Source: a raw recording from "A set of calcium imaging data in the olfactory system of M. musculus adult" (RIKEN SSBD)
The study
Two-photon GCaMP imaging in living adult mice of olfactory sensory neurons and of mitral/tufted cell dendrites in olfactory bulb glomeruli, under controlled nasal airflow and odor. Series vary airflow rate, odor, dilution, and periodic versus continuous airflow.

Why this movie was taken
It is one trial of many. The field is olfactory bulb glomeruli, with signal from mitral/tufted cell dendrites (inferred); GCaMP variant not recorded. Odor: benzaldehyde 1:2000 (inferred from the file label), with artificial sniffing at one cycle per 0.6 s (inferred). Odor onset, about 43 s, is inferred from other trials, not recorded; offset is not given. Both panels show the same 509 x 24 µm strip, 0.66 µm per displayed pixel (enlarged 3x). Top: fluorescence, gray, fixed contrast. Bottom: dF/F against the mean of 36-41 s; black no change, red +30%, yellow +80%, white +150% or more, blue -25%, cyan -50%. 264 frames, 0.106 s apart, each the mean of 3 scans, covering 36.0-63.9 s of a 70 s recording. The dF/F is blurred (4 µm), detector offset is not subtracted, and motion and bleaching are uncorrected, so drift can mimic change. No glomerulus is labelled.

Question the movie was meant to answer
Does fluorescence along the strip change during the trial, where, in which direction and when, and does any change follow the sniff cycle?

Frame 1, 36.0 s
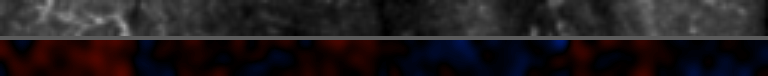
The mitral and tufted cells are in their pre-odor state here, with calcium in their dendrites close to its resting level. Each of these output neurons sends an apical dendrite into usually one glomerulus, where its tuft receives glutamate from sensory axons that share one odorant receptor. Periglomerular and short-axon cells inhibit the tufts and the axon terminals. GCaMP therefore reports calcium entering with synaptic drive and spikes, and a drop can report inhibition of ongoing firing.

The strip probably crosses several glomeruli: diffuse patches of dendritic neuropil are separated by dim gaps, and brighter branched processes, probably dendrites, stand out at one end. Resting brightness also depends on expression and depth, so it does not rank activity.

The trial asks which tufts benzaldehyde excites or suppresses, and whether they follow the 0.6 s artificial sniff. Airflow alone can drive sensory neurons, in other work partly through mechanosensitivity, so rhythm could exist before odor.

At this moment the region with the branched processes sits modestly above its own baseline mean, while a neuropil patch past the middle sits slightly below. Spontaneous or airflow-driven activity could do this, but so could noise or slight tissue motion; one frame cannot show a rhythm.

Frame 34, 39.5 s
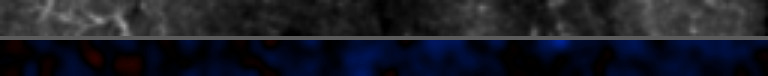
The mitral and tufted cells are already being driven in a rhythm before odor. Calcium in the branched tuft rises to about 5-10% above its mean and falls to 5-8% below every 0.6 s, with peaks near 36.6, 37.3, 37.9, 38.4 and 39.1 s. That period is the artificial sniff, so nasal airflow probably releases a volley of glutamate from this tuft's sensory axons once per cycle; in other work these axons and the bulb's output cells lock to sniffing without odor, at least partly through mechanosensation [PMC7378796]. The rhythm runs through the whole tuft and stops at one border, as expected if its cells share one glomerulus.

The dim neuropil before the middle and the far-end tuft pulse at the same period, each by about 3%. The tuft beside the branched dendrites stays almost flat, so its receptor seems insensitive to plain airflow. The patch past the middle wanders by a few percent over a second or two, probably spontaneously. A brightness change common to the field cannot explain these differences, and tissue movement along the strip is far too small; a local focus effect is not excluded.

The slight dip over most of the strip at 39.5 s comes just after a trough of the rhythm, so it is weak evidence for inhibition.

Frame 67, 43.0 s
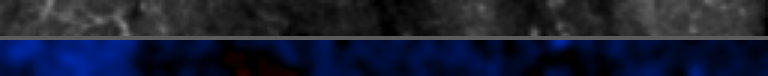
The branched tuft keeps cycling with the sniff right up to the presumed odor onset, so its low at 43.0 s is one more trough rather than a loss of activity. Its calcium peaks near 40.2, 40.9, 41.5, 42.0 and 42.7 s and bottoms near 40.0, 40.6, 41.2, 41.8, 42.4 and 43.0 s. The mitral and tufted cells therefore still receive a sensory volley with each breath of air. The whole cycle has eased down by about 4% since the start, and the latest trough reaches 11% below the mean. Slightly weaker drive, bleaching or slow drift could do that, and benzaldehyde need not be involved.

The dim neuropil before the middle and the far-end tuft go on pulsing at the same period, by about 3% each, and the tuft beside the branched dendrites stays flat. The patch past the middle behaves differently: it holds about 3-6% above its mean from 41.4 to 42.4 s, then sinks 5% below by 43.0 s. Such slow swings, unrelated to the sniff, suggest spontaneous activity of another glomerulus. If the rhythm continues undisturbed, the branched tuft should rise again near 43.3 s.

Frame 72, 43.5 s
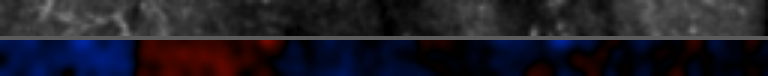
The branched tuft completes another sniff-paced calcium cycle. It climbs from its trough at 43.0 s to about 4% above its mean at 43.3 s, where the 0.6 s rhythm predicts a peak, and is 8% below again by 43.5 s. Airflow-driven sensory input still reaches these cells normally, so nothing has yet suppressed them.

As this tuft falls, the adjoining tuft gains calcium as a block. It is still at its mean at 43.4 s and about 7% above it throughout at 43.5 s. That is small, but this tuft has been almost motionless and has shown no airflow rhythm, so the rise marks a new input. The abrupt border suggests a second glomerulus with its own sensory axons. The timing fits the first odor-laden sniff, with benzaldehyde just beginning to excite the receptors feeding this tuft, although a spontaneous fluctuation remains possible until the rise grows.

The opposite changes across the border argue against a uniform focus shift. Lateral inhibition is not needed to explain the branched tuft's fall, since it was due for a trough.

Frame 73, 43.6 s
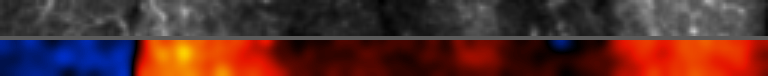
Benzaldehyde has probably now reached the olfactory epithelium, because two separate tufts take on calcium strongly within about 0.1 s. The tuft beside the branched dendrites, already slightly up at 43.5 s, climbs to roughly 30-60% above rest, which makes its earlier rise likely to be the start of an odor response. The far-end tuft goes from near rest to about 30-40%, so it starts about one frame later. That lag could reflect receptor sensitivity or sensory-axon timing within the sniff. Glutamate from those axons probably depolarizes the tufts and triggers spike bursts, admitting calcium through NMDA receptors and voltage-gated channels.

The neuropil between them rises only weakly, by about 10%, with a stronger patch past the middle; this could be modest drive or out-of-focus light from active tufts.

The branched tuft stays about 12% below its mean right up to the sharp border. Lateral inhibition could hold it down, but its 0.6 s rhythm also predicts a trough here, so nothing yet shows that the odor has affected it.

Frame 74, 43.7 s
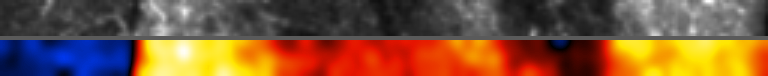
The first benzaldehyde response, if that is what this is, now spreads to more glomeruli while the earlier responders keep climbing. In 0.1 s the tuft beside the branched dendrites goes from about 30-60% to roughly 65-120% above rest, and the far-end tuft reaches about 75-80%, so calcium entry still outpaces clearance.

The neuropil between them rises from about 10% to about 30%, and the patch past the middle to about 40-60%. Scattered light from the strong tufts is now a weaker explanation: the dim gap directly beside the far-end tuft gains only a few percent. The middle cells therefore probably receive their own sensory input, arriving later or building more slowly, perhaps from receptors less sensitive to benzaldehyde.

The branched tuft remains about 14% below its mean against the most active neighbour, already lower than any trough before odor. Its cells lack effective drive now. The next test is its expected upswing near 43.9 s: if that fails to come, the odor has silenced its airflow input or its output cells.

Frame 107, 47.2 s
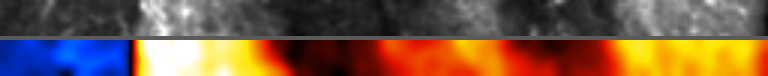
Benzaldehyde drives its tufts in pulses, one per sniff, and at the same time abolishes the rhythm of the branched tuft. The patch past the middle swings between about 80 and 120% above rest, and the far-end tuft between about 110 and 138%, with shared peaks near 44.4, 45.0, 45.6, 46.2 and 46.8 s. Each odor-laden sniff probably delivers a fresh volley from the sensory axons. The tuft beside the branched dendrites exceeds 150% over much of its area and pulses too.

All three then decline. By 46.6-47.2 s the far-end tuft cycles between about 73 and 102% and the patch between about 46 and 81%, while the strongest tuft still averages above 120%. The neuropil just before the patch is brief: about 60% at 44.0 s, 25% by 44.9 s and under 10% by 47.2 s. Uneven decay argues against bleaching; sensory adaptation and GABAergic inhibition of terminals or tufts could cause it, or falling odor delivery.

The branched tuft misses its upswing at 43.9 s and every later one, sinking to about 21% below its mean by 44.9 s with ripples of about 0.5%. A level below its earlier troughs, held flat, means its airflow drive no longer moves its calcium detectably.

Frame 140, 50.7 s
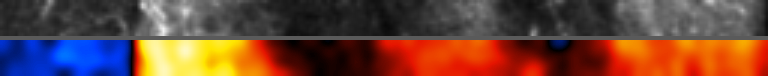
The benzaldehyde-driven tufts keep firing once per sniff while the average response sinks. The tuft beside the branched dendrites swings between about 125 and 90% above rest every 0.6 s, the patch past the middle between about 57 and 35%, and the far-end tuft between about 66 and 47% by the end of the interval. Calcium drops by a fifth or more within 0.3 s of each peak, so clearance is fast and every new peak needs a new sensory volley. The odor is therefore still arriving.

Averaged over the sniff, the strongest tuft falls only from about 120 to 110%, but the far-end tuft from about 85 to 57% and the patch from about 60 to 45%. Receptor adaptation or presynaptic inhibition that differs between glomeruli fits better than bleaching; a slowly falling odor concentration would also weaken them unequally.

The tufts do not peak together. The strongest leads the patch by about 0.06 s and the far end by about 0.09 s in each sniff, so the odor is represented in time as well as strength.

The branched tuft stays flat at about 22% below its mean, with ripples near 0.5%, so no upswings are hidden between these moments.

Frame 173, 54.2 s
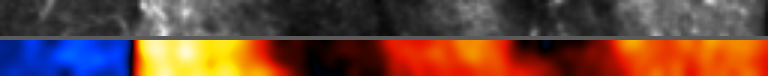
The strongest benzaldehyde-driven tuft and the patch past the middle settle into a steady rhythmic response, while the far-end tuft is still adapting. Averaged over the sniff, the tuft beside the branched dendrites holds near 105-110% above rest and the patch near 40-45%, so each volley now replaces about the calcium lost since the last one. The far-end tuft keeps slipping, from about 57 to 43%, so its sensory input or release is still weakening.

All three pulse with every sniff, by about 40% in the strongest tuft and 25-30% in the others. The low values at 52.5 s and the higher ones at 53.6 s are a trough and the fall from a peak of this rhythm, not a shared lull. The order within the sniff is unchanged: the strongest tuft peaks first, then the patch, then the far end, about 0.1 s after the first. Receptor sensitivity, axon timing or local inhibition could set that order.

The branched tuft stays flat at about 21% below its mean, without any detectable sniff rhythm. Persistent inhibition of its cells or silencing of their sensory axons would both do this.

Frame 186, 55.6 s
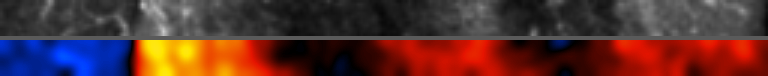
The benzaldehyde-driven tufts fire two more sniff pulses, then lose calcium together as the next volley fails to come. The tuft beside the branched dendrites peaks near 54.7 and 55.2 s at about 120% above rest on average, with a normal trough near 83% at 54.9 s. After the second peak it falls through that level to 72% at 55.5 s and 57% at 55.6 s, where an upswing was due. The patch past the middle peaks at the same two times and drops to about 24%, and the far-end tuft, which peaks slightly later, to about 23%. These two cycles continue the 0.6 s rhythm of the whole odor response, so the missing volley stands out. All three tufts losing it at once suggests that odor delivery has ended, although one weak sniff cannot yet be excluded.

The branched tuft stays flat at about 21% below its mean through both pulses. At 55.6 s it lifts slightly, to 17% below, the largest move it has made since its suppression settled. Its inhibition may be starting to fade, or its sensory axons may be responding to airflow again, just as the odor drive to its neighbours fails.

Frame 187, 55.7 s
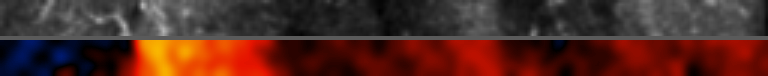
The branched tuft escapes its long suppression just as the benzaldehyde-driven tufts lose calcium. Within 0.1 s it climbs from about 17% below its pre-odor mean to 2% below, with slight excess in places, and its dendrites brighten. A rise this fast needs new calcium entry, so its mitral and tufted cells have probably resumed firing. The tuft across the border falls to roughly 30-65% above rest and the far-end tuft to about 14%, so a uniform brightness change cannot explain it.

The opposite changes fit odor delivery ending: as driven glomeruli weaken, short-axon cells that link glomeruli and local periglomerular cells would inhibit less, and airflow-driven input could again excite the branched tuft. Both cell types inhibit mitral cells in other work [PMC6565375]. Direct relief of its sensory axons from benzaldehyde would look similar. The dim neuropil between the responders gains about 5%, which fits its own small sniff pulse rather than disinhibition. The branched tuft's pre-odor rhythm, carried forward, predicts a peak near 55.9 s, so this rise also comes at the right moment in the sniff.

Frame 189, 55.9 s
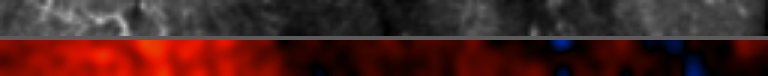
The branched tuft overshoots its resting level, so this is more than a return to baseline. Calcium in its dendrites climbs from near the pre-odor mean to about 15-20% above at 55.8 s and 20-25% at 55.9 s, across the whole tuft and about twice as high as the pulses before odor. The peak falls 21 sniff periods after the last one before odor, at 43.3 s, so the airflow rhythm seems to have continued in the nose while this tuft was silent. Its mitral and tufted cells probably fire an enlarged burst: inhibition lifts, membranes primed by long hyperpolarization fire readily, and airflow supplies the drive. A sensory off-response would look similar.

The benzaldehyde-driven tufts keep losing calcium. The neighbour falls to about 25% above rest, nearly erasing the contrast at their border, while the patch past the middle is near 7% and the far-end tuft near 2%. The far-end tuft loses about a quarter of its signal per 0.1 s at first, much as it did after each sniff peak during odor, so plain clearance without new input explains its emptying. Loss from all the responders favours odor delivery ending over one weak sniff.

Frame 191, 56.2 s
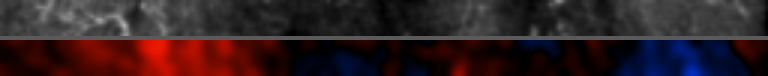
The branched tuft's overshoot is a calcium pulse rather than a lasting plateau. Its dendrites fall from about 20-25% above rest at 55.9 s to 16-19% at 56.0 s and about 10% by 56.2 s, so its mitral and tufted cells have probably stopped bursting while GCaMP and calcium clear. Rise and fall together take about 0.5 s, much like each cycle before odor, so airflow is probably pacing the tuft again. The trough, however, stays above the pre-odor mean, where earlier troughs went 5-11% below it. Either drive is stronger than before odor, or post-inhibitory rebound adds to it. A second pulse near 56.5 s would continue the rhythm.

The adjoining tuft loses little more, staying near 18% above rest and about 24% closest to the border, which re-emerges as the branched tuft falls faster. This residue could be slow calcium clearance, lingering benzaldehyde drive or a small volley of its own.

The far-end tuft sinks as a block to about 6% below rest. After-hyperpolarization, adapted sensory axons or inhibition could cause this undershoot; drift or bleaching remains possible.

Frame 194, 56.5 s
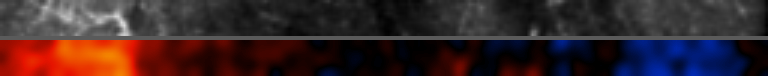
The branched tuft fires a second calcium pulse on schedule, so its mitral and tufted cells are again paced by the 0.6 s rhythm they followed before odor. Its calcium turns up at 56.3 s, averages 27% above rest at 56.4 s and 36% at 56.5 s, and exceeds 45% along parts of the branched dendrites, one cycle after the 55.9 s peak. Airflow-driven sensory input is the likely drive, as before odor, but each burst now starts from a higher level and climbs further.

The second pulse already exceeds the first, so post-inhibitory rebound enlarging only the first cycle looks unlikely; fading inhibition or a growing sensory off-response fits better.

The adjoining tuft falls from about 18% to 9% above rest without rising with the branched tuft, which fits calcium clearance after odor drive ends and argues against a focus shift shared by both. The far-end tuft sinks to about 10% below rest and stays low through this half sniff, making a brief trough less likely than after-hyperpolarization, weakened input or drift.

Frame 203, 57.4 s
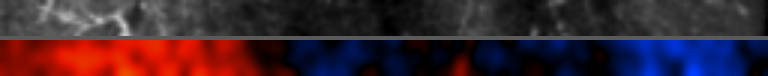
The two neighbouring tufts now follow the sniff at opposite phases. The branched tuft falls from about 37% above rest at 56.6 s to 21% by 56.8 s, fires a third pulse to 42% at 57.1 s, just over 50% along its dendrites, and is back near 24% at 57.4 s. With peaks near 55.9, 56.5 and 57.1 s, it keeps to the time grid set before odor, so airflow-paced sensory input is very likely.

The adjoining tuft rises in those troughs, to about 15% at 56.8 s and 23% at 57.4 s, and slightly higher beside the border. It showed almost no rhythm before odor, and during odor it peaked earliest in the sniff. It now peaks about 0.3 s, half a sniff, after its neighbour. The input that moves it has therefore changed. Its sensory axons may respond to lingering odor on another part of the airflow cycle, or inhibition recruited by the branched tuft may push its cells into the gaps. Sniff-locked movement along the tissue is too small to explain it.

The far-end tuft stays about 12-14% low through both phases, so a sniff trough does not explain it; weakened input, inhibition or slow drift remain.

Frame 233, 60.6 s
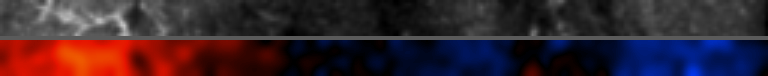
The adjoining tuft mounts a slow second response after odor, on which its sniff pulses ride. From about 12% above rest at 57.1 s it builds over successive sniffs to peaks of 33% at 58.0 s, 38% at 58.6 s and 45% at 59.2 s, nearly 60% beside the border, then declines to about 13% by 60.6 s. This is not leftover odor calcium, which had already cleared. A delayed sensory after-response, odor lingering in mucus, or slow release of this glomerulus from inhibition could cause it. The patch past the middle and the far-end tuft do not join in.

The branched tuft pulses every 0.6 s and also swells: its peaks grow to about 46% at 58.2 and 58.9 s and ease to 39% at 60.1 s, above troughs near 20%. The two tufts keep taking turns, the neighbour peaking half a sniff later, until its pulses fade by about 60 s. Inhibition from one glomerulus onto the other could enforce such alternation, but different timing of sensory input is as likely.

The far-end tuft is lowest near 58.1 s, about 16% below rest, and eases to about 10-12% low. Recovery argues against bleaching alone, and its airflow pulse is now only about a third of its pre-odor size.

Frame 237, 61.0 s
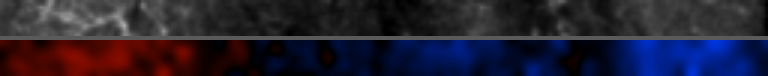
The branched tuft completes another sniff pulse, while its neighbour sinks without one. Its calcium peaks at about 34% above rest at 60.7 s, six sniffs after the 57.1 s pulse, then falls through 16% at 60.9 s to 11% at 61.0 s. Its mitral and tufted cells probably burst briefly as airflow excites their sensory axons, then quieten while calcium clears. The peaks are lower than around 58-59 s and the trough is deeper, so the swell that followed odor is subsiding in this tuft too. The dendrites dim in place, so movement along the strip is an unlikely cause.

The adjoining tuft was due to peak near 61.0 s but declines steadily, from 13% to 5% above rest. Its slow after-response is ending, and the alternation with the branched tuft has faded with it, as expected if both depended on the same lingering drive.

The far-end tuft dips from about 11% to 14% below rest in step with the branched tuft's fall. A change this small fits a remnant of its own airflow pulse better than a fresh loss of activity. Its low average could reflect weak input, inhibition or drift.

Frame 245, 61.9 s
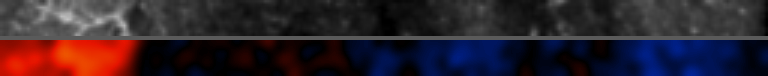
The branched tuft keeps its sniff rhythm through nearly two more cycles, so airflow still paces its mitral and tufted cells. Its calcium climbs from 11% above rest at 61.0 s to 29% by 61.2-61.4 s, falls to 13% at 61.6 s and is back at 30% at 61.9 s. The troughs lie 0.6 s apart and the peaks keep to the time grid set before odor. Each sniff probably triggers a short sensory volley and burst; calcium then only partly clears, leaving the tuft above its pre-odor mean. The swing is still larger than before odor, so the cells remain more responsive or more strongly driven than at the start.

The adjoining tuft fades to rest and shows no rise at 61.6 s, so its after-response and its turn-taking with the branched tuft have ended. It is again the flat, airflow-insensitive tuft it was before odor.

The far-end tuft stays about 8-14% low, slightly deepest in the branched tuft's troughs. This small modulation repeats at the same phase as its pre-odor rhythm, so some airflow drive probably persists, at less than half its former size. The dim neuropil before the middle also pulses weakly again.

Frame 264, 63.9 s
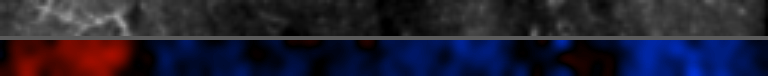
The branched tuft keeps pulsing to the end, so airflow still paces its mitral and tufted cells about 8 s after the benzaldehyde response collapsed. Its calcium peaks at about 29-32% above rest near 62.5, 63.1 and 63.7 s, with troughs of 9-12% near 62.2, 62.8 and 63.4 s, and is falling again at 63.9 s. The spacing holds at 0.6 s. Each burst lifts calcium by about 20%, against about 14% before odor, and the troughs no longer reach the pre-odor mean. The tuft therefore ends the trial more active than it began, though less so than at its height near 59 s. Lasting disinhibition or sensitized sensory axons could do this, and so could slow focus drift for the raised level.

The adjoining tuft sits 3-4% below rest without pulses, so its drive seems spent. The dim neuropil beyond it pulses by about 2% with each sniff, as it did before odor.

The far-end tuft stays about 7-13% low with a weak sniff ripple, and the patch past the middle is mostly 5-8% low. Lasting adaptation or inhibition of these former responders is plausible, but bleaching or focus drift could also contribute.

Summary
Mitral and tufted cells receive glutamate from odorant-specific sensory axons in glomeruli, while local interneurons inhibit tufts and axon terminals; GCaMP reports the resulting dendritic calcium. Before odor, the branched tuft pulsed every 0.6 s by about 7% either side of its mean, probably driven by airflow; the far-end tuft and the dim neuropil before the middle pulsed by about 3%, and the adjoining tuft hardly at all. From 43.5-43.7 s, probably as benzaldehyde arrived, the adjoining tuft, the far-end tuft and the patch past the middle gained calcium, exceeding 150%, 130% and 110% by 44.5 s; the dim neuropil peaked briefly near 60%. The responders then pulsed with every sniff. The adjoining tuft held near 105-110%, the patch fell to about 43% and the far end was still declining at 54 s. The branched tuft sank to 21% below its mean and lost its rhythm.

After 55.2 s the responders missed a volley and emptied, probably because odor ended. The branched tuft resumed pulsing at 55.9 s, larger and from a higher level, to the end. The adjoining tuft built a slow second response peaking near 45% at 59.2 s and gone by about 61 s; the far-end tuft stayed below rest.

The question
Yes, fluorescence changes along the strip, by region and in both directions: three regions rise from 43.5-43.7 s and collapse after 55.2 s, while the branched tuft falls and then rises above rest from 55.8 s. The frames at 43.7 and 55.6 s show the opposite directions across one border; those at 57.4 and 63.9 s show the later reversal.

The changes follow a 0.6 s cycle. The branched tuft shows it for about 12 cycles before odor and 13 after, in nearly the same timing. All three responders show it during odor, swinging by about 25-40%, with the adjoining tuft about 0.1 s ahead of the far end. Movement along the strip at this rhythm is below 0.1 µm, too small to cause it. Focus changes and true odor times remain unsettled, and without an airflow trace the link to the sniff rests on the inferred period.

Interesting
1. Odor abolished the airflow rhythm of the branched tuft: its swing fell at least tenfold, below its earlier troughs, within about one sniff of odor arrival, then returned enlarged on nearly the same time grid. Lateral inhibition from driven glomeruli could do this; in other work it comes from only a few surrounding glomeruli [PMC6367436]. Benzaldehyde silencing the tuft's own sensory axons is the alternative. Suppression is sure, the cause is not. Imaging axons and tufts together, with periglomerular or short-axon cells silenced, would separate these.

2. The adjoining tuft answered benzaldehyde early in each sniff, but in its slow after-response it peaked about 0.3 s after the branched tuft. Odor retained in mucus and sampled on another part of the airflow cycle, or inhibition alternating between neighbours, could explain both. The slow rise and the lag are well supported in this trial; the cause is a guess. Repeating the trial with recorded airflow, and with odor cleared quickly from the nose, would test it.

3. The far-end tuft, a strong responder, stayed about 10-16% below rest from 56.5 s to about 61 s, then mostly about 8-14% below, and its airflow pulse shrank to less than half its pre-odor size. The weaker pulse suggests adapted sensory input or lasting inhibition rather than drift alone; confidence is moderate. Blank trials, a calcium-insensitive reference and a second odor pulse would test it.

